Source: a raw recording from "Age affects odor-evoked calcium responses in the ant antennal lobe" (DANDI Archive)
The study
The authors image calcium in the antennal lobe of living clonal raider ants (Ooceraea biroi) given general odorants or alarm pheromones, at 3% or 48% in paraffin oil, or the oil alone. They ask whether odour coding differs between young, nurse-like ants (about two weeks old) and older, forager-like ants (about two months old).

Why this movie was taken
It is one recording of many in that collection, not chosen for what it shows, and may be uneventful. A 61-day-old worker receives 3% 3-hexanone, a general odorant, triggered from 2.4 to 7.4 s. GCaMP6s in Orco-positive olfactory sensory neurons reports calcium in their axons in the glomeruli. Right antennal lobe, two-photon; up is lateral, right is anterior. Top row: mean of 4 planes 25-70 µm deep; bottom row: mean of 4 planes 85-130 µm deep; glomeruli outside these planes are missed. Left: fluorescence, contrast set per row. Right: dF/F against the first 3 volumes (dark grey none, brighter a rise, black a fall). 40 volumes, 1.21 s apart, 0 to 47.18 s; 0.385 µm per pixel. Planes were aligned in x and y only: depth motion can give flicker or lobe-wide mottling, and bleaching slow dimming; neither is corrected.

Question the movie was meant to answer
Does fluorescence in the lobe change around the odour pulse, and if so where, when and for how long?

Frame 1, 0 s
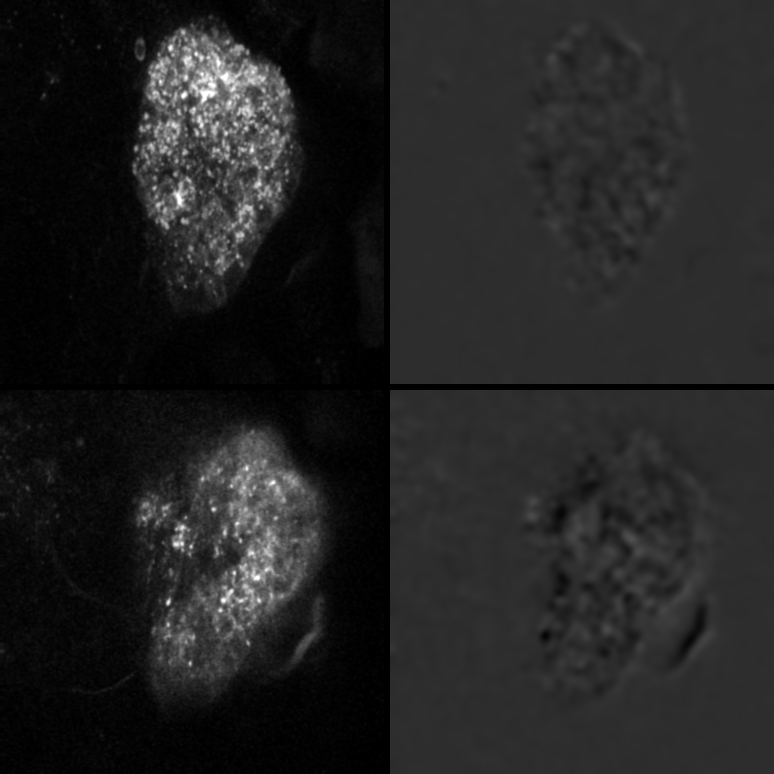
The antennal lobe is at rest, about two seconds before the odour is due. It is the ant's first olfactory relay: sensory neurons in the antenna send axons here, and those expressing the same receptor generally converge on one glomerulus. Orco, the co-receptor, forms odour-gated cation channels with tuned receptors. Binding depolarises the neuron, spikes reach its terminals, and calcium entering there drives transmitter release onto projection and local neurons. GCaMP6s sits in these sensory axons, so a rise would report input to a glomerulus, not the lobe's output. The pulse of 3-hexanone asks which glomeruli this forager-aged worker's receptors recruit, and for how long.

Resting GCaMP6s already outlines the axon terminals: they pack the superficial lobe with bright puncta, while deeper they form a more uneven neuropil around a dim centre, with a small bright cluster on its posterior side. Individual glomeruli are hard to separate by resting signal alone. No glomerulus-shaped rise stands out in dF/F, as expected for a volume that belongs to its own baseline. The fine adjacent light and dark patches, strongest in the deep lobe, and the dark strip along a structure outside its anteromedial edge probably reflect slight movement rather than calcium.

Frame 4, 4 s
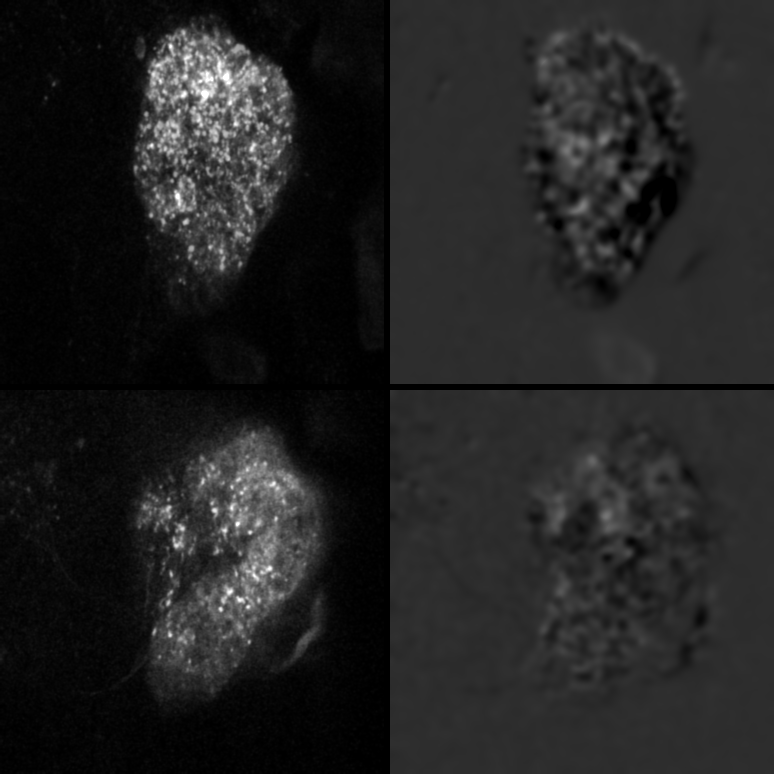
About a second into the pulse, the brain has probably shifted in depth, so odour-driven calcium cannot yet be separated from movement. Through 2 s the lobe stayed near baseline with only faint mottling. Then, in one volume, the superficial terminals broke into a coarse mosaic of rises and falls, with the deepest fall along the anteromedial edge and another at the medial tip. A faint rounded profile also appeared in the tissue medial to the lobe, and the fine processes beside the deep lobe changed course. Odour-evoked calcium in Orco axons would explain neither, but new tissue entering the planes would.

Some receptors can be inhibited by an odorant, lowering calcium in their terminals, but these falls have ragged outlines rather than a glomerulus's. The deep lobe brightens modestly in rounded patches toward its posterolateral side; these might be weak input to glomeruli and would need to persist to count. The ant may have moved in reaction to the odour, though that is a guess.

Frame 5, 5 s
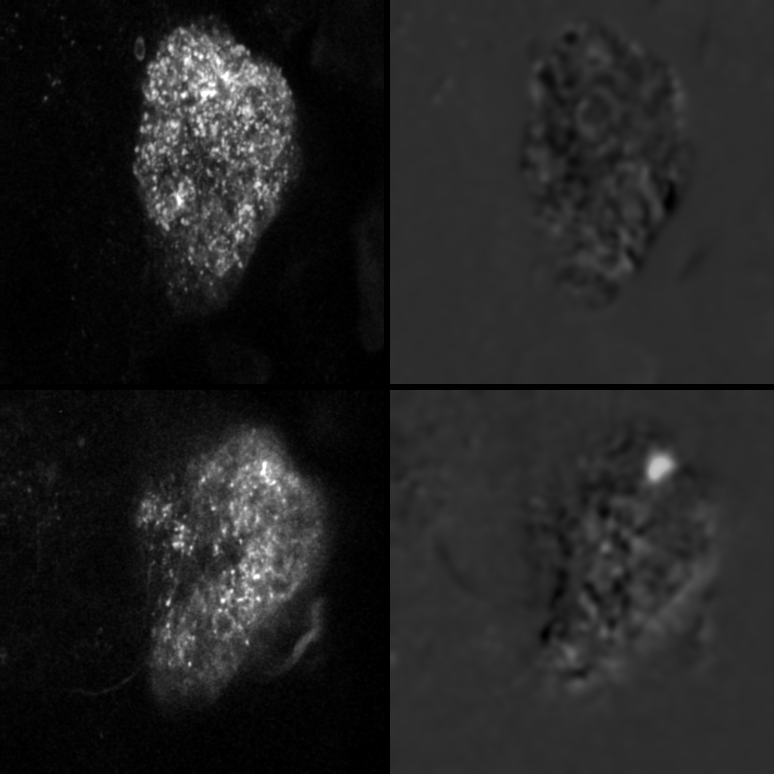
3-hexanone has probably now driven one group of Orco neurons: their axons fill with calcium in a single compact, rounded, glomerulus-sized spot at the lateral, anterior side of the deep lobe. The fluorescence there brightens too, over a cluster of terminals that barely stood out one volume earlier. The rise comes about 2.4 s after the trigger, a lag that odour delivery, volume sampling and GCaMP6s's rise time could together explain. Such a focal signal would fit neurons sharing one receptor, or a few similarly tuned ones, converging on one or two adjoining glomeruli.

Movement is a weaker explanation, because the spot appears as the superficial mosaic and medial profile fade, and it has no matching fall beside it. Its persistence will be the test. The deep posterolateral patches noted at 4 s did not last, so they were probably movement rather than input. The superficial lobe shows no comparable response, only a residual dark anteromedial edge.

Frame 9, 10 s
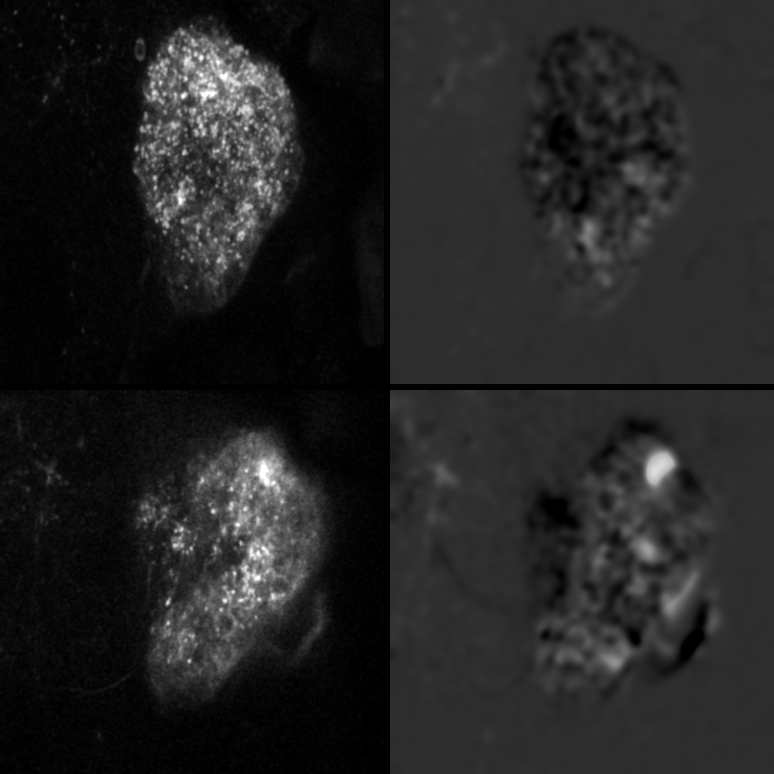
The responding Orco axons keep loading with calcium to the end of the pulse and stay loaded more than 2 s beyond it. The lateral, anterior glomerulus-sized spot widens slightly by 6 s, climbs to roughly 175% above baseline at 7 to 8 s and is only a little lower at 10 s, while its terminals merge into a bright glow. This persistence strengthens the reading of real sensory input to one glomerulus, or two adjoining ones. Lingering odour, continued firing or GCaMP6s's slow decay could each sustain it.

A second group of axons probably responds in the superficial lobe. At 6 s a small spot, with a weaker streak about 20 µm long running toward the medial tip, rises 60 to 70% above baseline and holds to 10 s while the mottling around it changes. A patch near the centre of the deep lobe climbs over the same volumes, to about 60% by 7 s, so it is probably a weaker input too; another near the medial end brightens less steadily. The brain also drifts in depth: the posterior cluster's surroundings darken from 7 to 10 s, the process beside the anteromedial edge leaves a deep fall, and branched processes emerge posterior to the lobe. Drift could add to the weaker patches.

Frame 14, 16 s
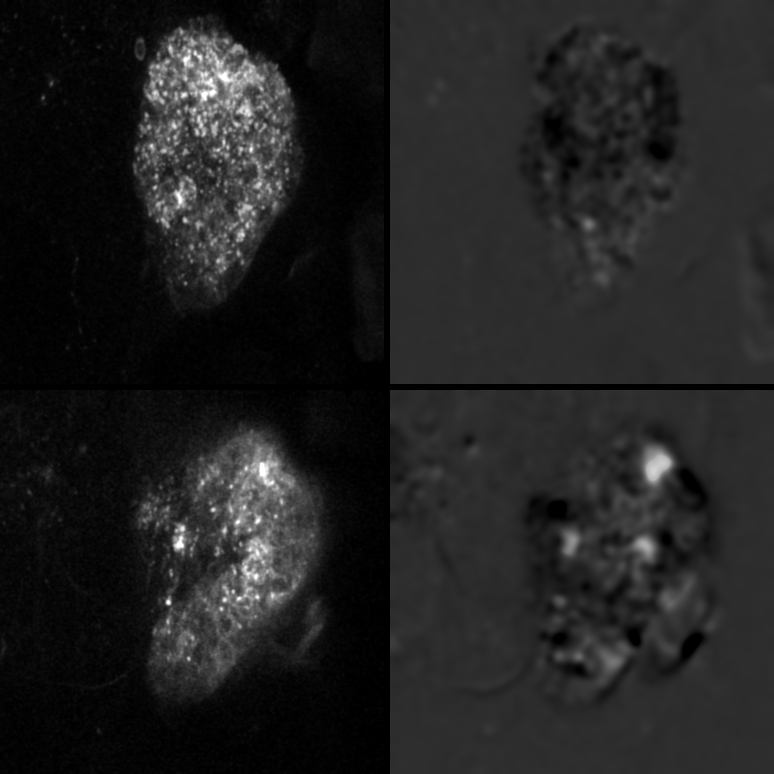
The Orco axons in the lateral, anterior glomerulus still hold raised calcium nearly 9 s after the pulse, but clearance has begun. Their dF/F spot stays compact in every volume while falling from about 160% to 125% above baseline, and the fluorescent glow contracts by 16 s toward a small bright core. GCaMP6s normally decays within a few seconds, so indicator decay alone probably cannot account for this duration; lingering odour or continued firing is likelier. Depth drift could also contribute to the contraction, since a dark rim appears beside the spot at 16 s.

The central deep patch stays in place at about 70% above baseline while the mottling around it changes, and the small superficial spot near the medial tip also persists, slightly weaker. Both therefore look like further, weaker inputs rather than drift. At 13 s part of the posterior cluster brightens by more than half within one volume, some 6 s after odour offset. The tissue around it scarcely changes at that moment, so a real, perhaps spontaneous calcium rise explains it better than terminals moving into the planes; in this species spontaneous transients are known from sensory neurons of pupae (PMC13733831).

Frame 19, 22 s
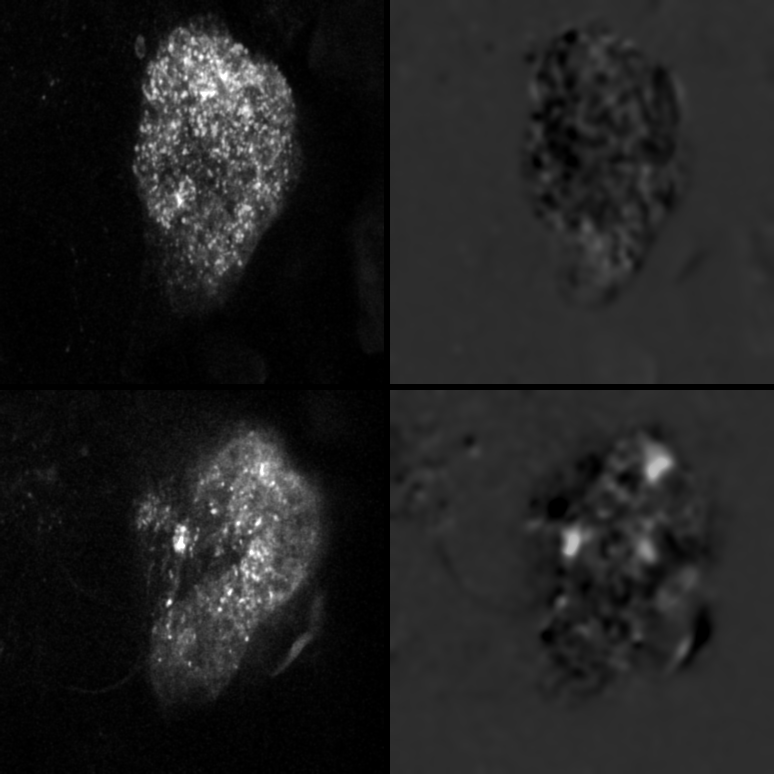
Calcium is leaving the Orco axons of the lateral, anterior glomerulus, slowly: nearly 15 s after the pulse their signal has fallen to about half its peak. The spot stays compact in every volume and is dimmer by 22 s. A steady fall in a fixed place suits gradual clearance after real input, with residual odour or prolonged firing probably slowing it; depth shifts add the volume-to-volume jitter.

The posterior cluster instead strengthens until about 19 s, then holds nearly as bright as the responding glomerulus. This late gain, out of step with the odour, suits spontaneous calcium better than a delayed response, although the neighbouring fall leaves some displacement possible. The central deep patch holds at 60 to 70% above baseline, falling only slightly. The superficial spot near the medial tip fades to about half its earlier rise, as a small response subsiding would; the remaining superficial axons show only fluctuating mottling.

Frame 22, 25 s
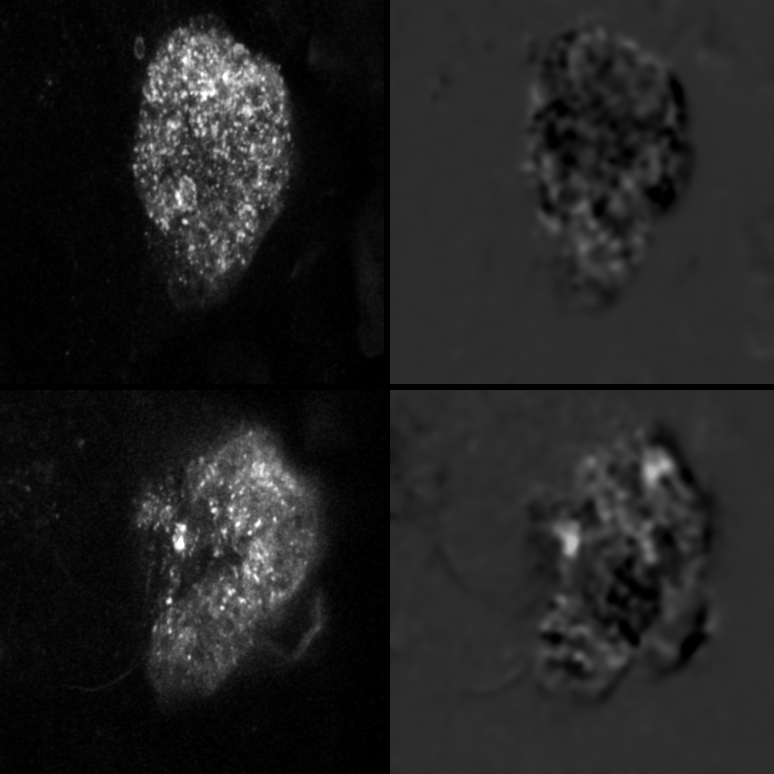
The Orco axons in the lateral, anterior glomerulus still show raised GCaMP6s signal about 18 s after the pulse, somewhat below half its peak by 25 s, so calcium continues to clear slowly. The spot is broad at 23 s, smaller at 24 s and patchy by 25 s, when a dark rim runs along the anterolateral edge of the lobe and the process beside its anteromedial edge bends into a new shape. The brain is therefore probably moving again, and terminals sliding out of the planes could add to the dimming and patchiness.

The posterior cluster stays bright throughout, while the fall beside it weakens at 23 s, returns at 24 s and fades again. Because the rise does not follow the fall, pure displacement is less convincing and a slow, perhaps spontaneous calcium rise more plausible. The central deep patch declines to less than half above baseline, and the superficial spot near the medial tip to a faint remnant, so both weaker signals subside as the main one does. The superficial lobe's dark anterior edge at 25 s fits a shifted lobe margin.

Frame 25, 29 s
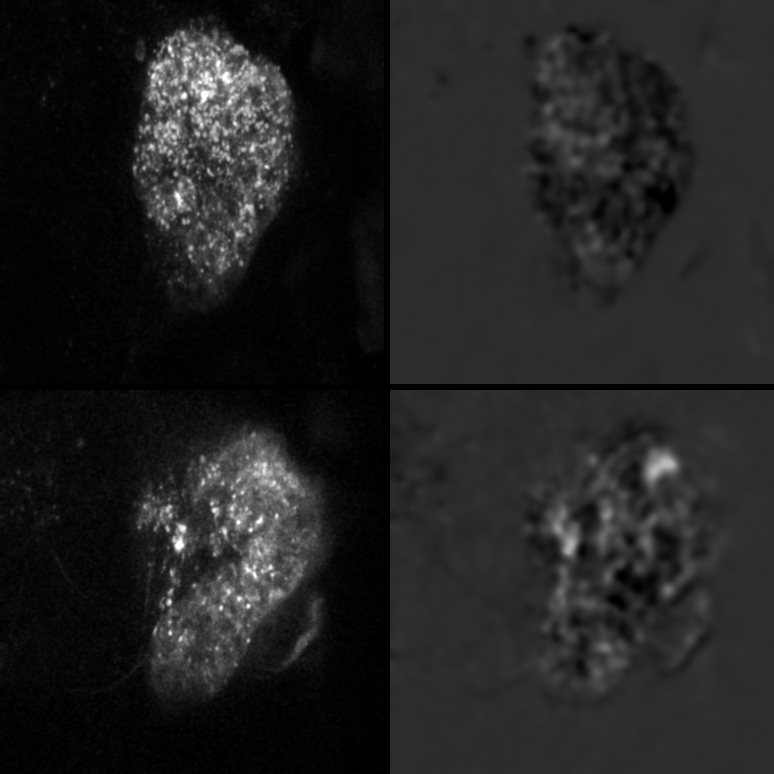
The Orco axons in the lateral, anterior glomerulus probably still hold raised calcium almost 22 s after the pulse, at a little over two fifths of its peak. At 28 s the process beside the anteromedial edge loses the deep fall it showed at 25 and 27 s, so that part of the brain has moved back toward its starting position. Yet the glomerular spot stays, and fills out into a compact patch at 28 and 29 s. A depth offset is therefore unlikely to be what sustains it, and the patchiness at 25 s now looks more like movement than sudden clearance. Residual odour or prolonged firing remains the likelier cause.

The posterior cluster responds differently to the same shift: its spot narrows, lengthens and dims a little, and dark flanks reappear beside it. Displaced terminals therefore regain some ground as an explanation, though a fading spontaneous rise is possible. The central deep patch keeps fading, to about a quarter above baseline. The superficial lobe flattens almost to uniform at 27 s, slightly below baseline as bleaching could produce, then mottles again, with only a remnant of the rise near its medial tip.

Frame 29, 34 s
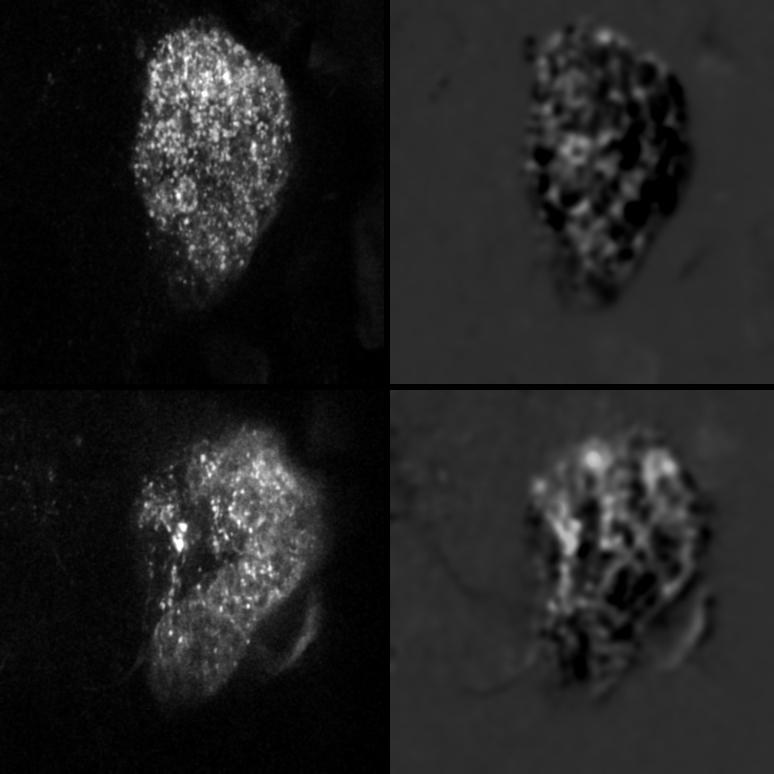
The brain has probably shifted in depth again, while the Orco axons in the lateral, anterior glomerulus keep a raised GCaMP6s signal more than 26 s after the pulse. Their spot stays compact to 33 s and is distorted but present at 34 s. By then the superficial terminals have broken into a coarse mosaic with deep falls along the anterior side, and a faint rounded profile reappears in the tissue medial to the lobe, much as at 4 s. No odour is being delivered now, so my guess that the ant moved in reaction to the odour at 4 s loses support.

A second rounded rise appears at 34 s on the deep lobe's lateral edge, posterior to the responding glomerulus, where only a faint speck showed before. Arriving with the shift, it is probably displaced terminals; spontaneous calcium would need to outlast the movement. The posterior cluster regains a compact bright spot from 30 to 33 s, then becomes ragged, so its earlier dimming was not a lasting decay.

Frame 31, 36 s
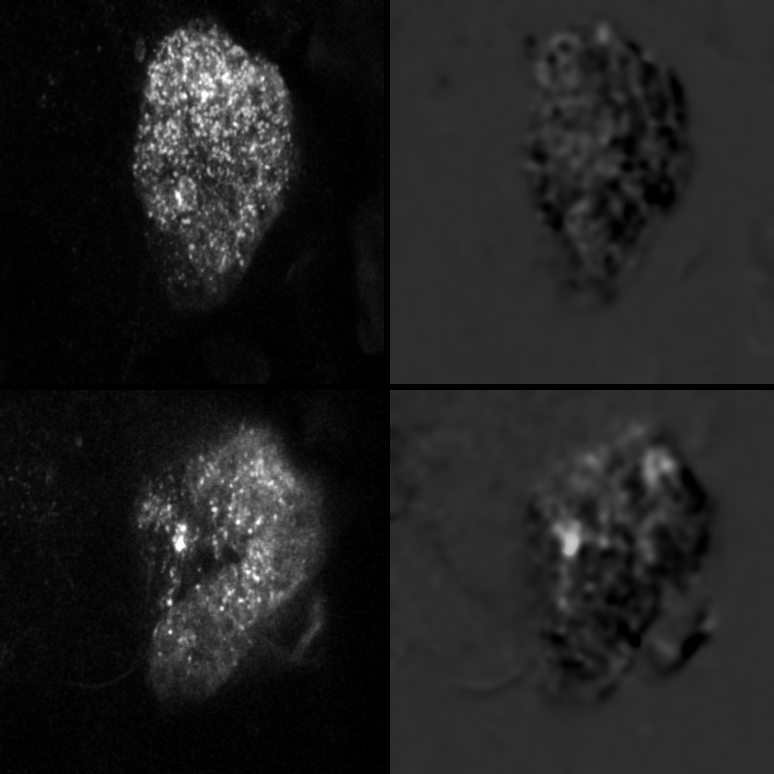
The brain probably moves most of the way back between 35 and 36 s, leaving the Orco axons in the lateral, anterior glomerulus with a compact but dimmer GCaMP6s rise almost 29 s after the pulse. The superficial mosaic and the medial tissue profile hold through 35 s, then fade together in one volume. The return is incomplete: the process beside the anteromedial edge again leaves a deep fall, and the lobe's anterior edge stays dark. The dimming continues the gradual decline of the preceding volumes, so slow calcium clearance is its likeliest main cause, with altered sampling of the terminals adding to it.

The second lateral rise also lasts to 35 s, then fades to a faint patch with the mosaic, which supports displaced terminals over spontaneous calcium. The posterior cluster does the opposite, sharpening into the deep lobe's brightest spot with little dark flank. That makes a real, perhaps spontaneous calcium rise there more plausible, although residual displacement remains possible. The earlier superficial rise near the medial tip is back at baseline.

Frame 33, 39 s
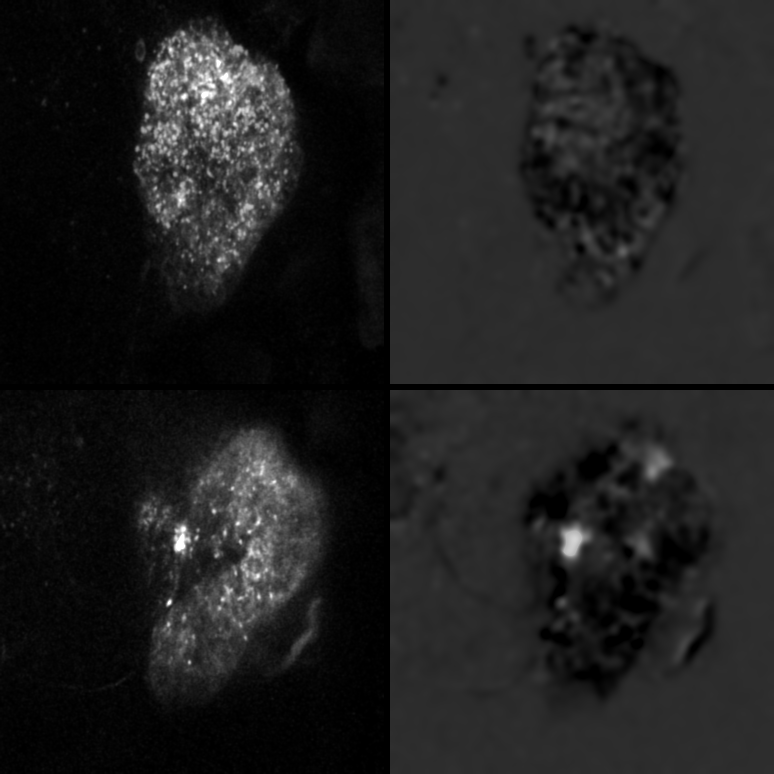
The Orco axons in the lateral, anterior glomerulus still carry a raised GCaMP6s signal about 31 s after the pulse, and it survives what is probably another depth shift. At 38 s the tissue profile medial to the superficial lobe is faintly back; by 39 s it is gone, the process beside the anteromedial edge has changed course, and the deep lobe's posterolateral side has turned from weak rises to deep falls. The glomerular spot stays compact, somewhat smaller and smoother, while the dark rim beside it largely disappears. Slow, incomplete clearance is plausible, but the movement prevents timing its end.

The posterior cluster remains bright and compact at 38 s, then intensifies at 39 s as most of the surrounding neuropil darkens. Keeping its place while the sampled tissue changes favours a real calcium rise, perhaps spontaneous, although displaced bright terminals could add to it. The central deep patch, which had faded along with the main response, re-emerges weakly at 39 s; arriving with the shift, this probably reflects resampled terminals rather than new input. Superficial axons show only changing mottling.

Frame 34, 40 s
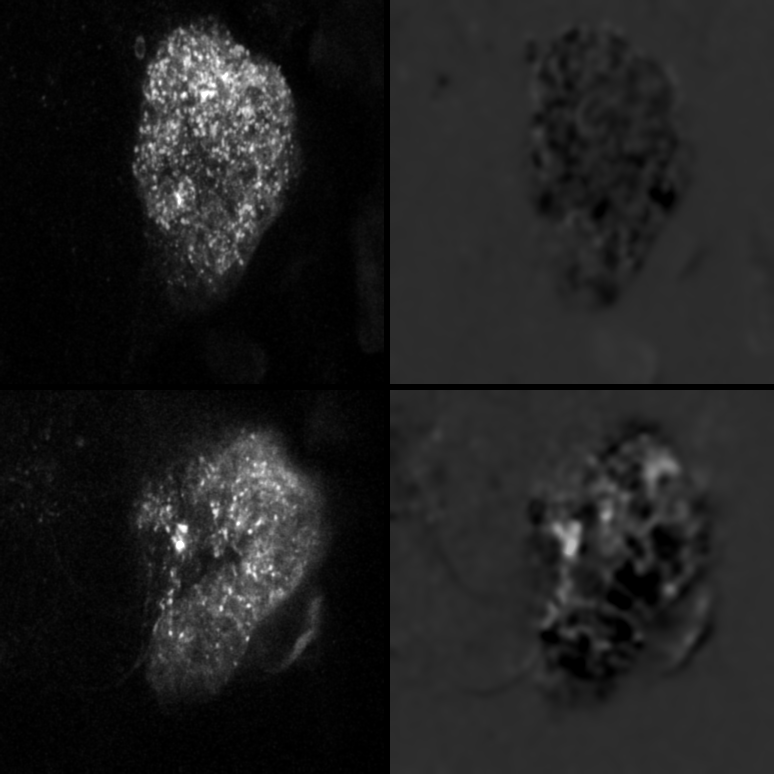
The brain has probably shifted in depth once more, and the Orco axons in the lateral, anterior glomerulus still keep a raised GCaMP6s signal about 32 s after the pulse. Their spot holds its place and roughly its brightness but becomes notched and irregular, as expected if a different slice of the same terminals is now sampled. Within one volume, the deep lobe's posterolateral falls give way to weak rises and its medial half darkens more deeply, a reversal that fits movement better than coordinated calcium changes.

The posterior cluster shrinks to a forked, dimmer spot, so its intensification at 39 s was probably at least partly displacement. A chain of bright puncta now runs medially from it along the lobe's edge, probably axons or terminals brought into the planes. The central deep patch's brief return at 39 s disappears with the shift, as resampled terminals would; this leaves its earlier, steadier rise intact as a probable response. Superficial axons flatten slightly below baseline without a focal response, although the medial tissue profile faintly returns.

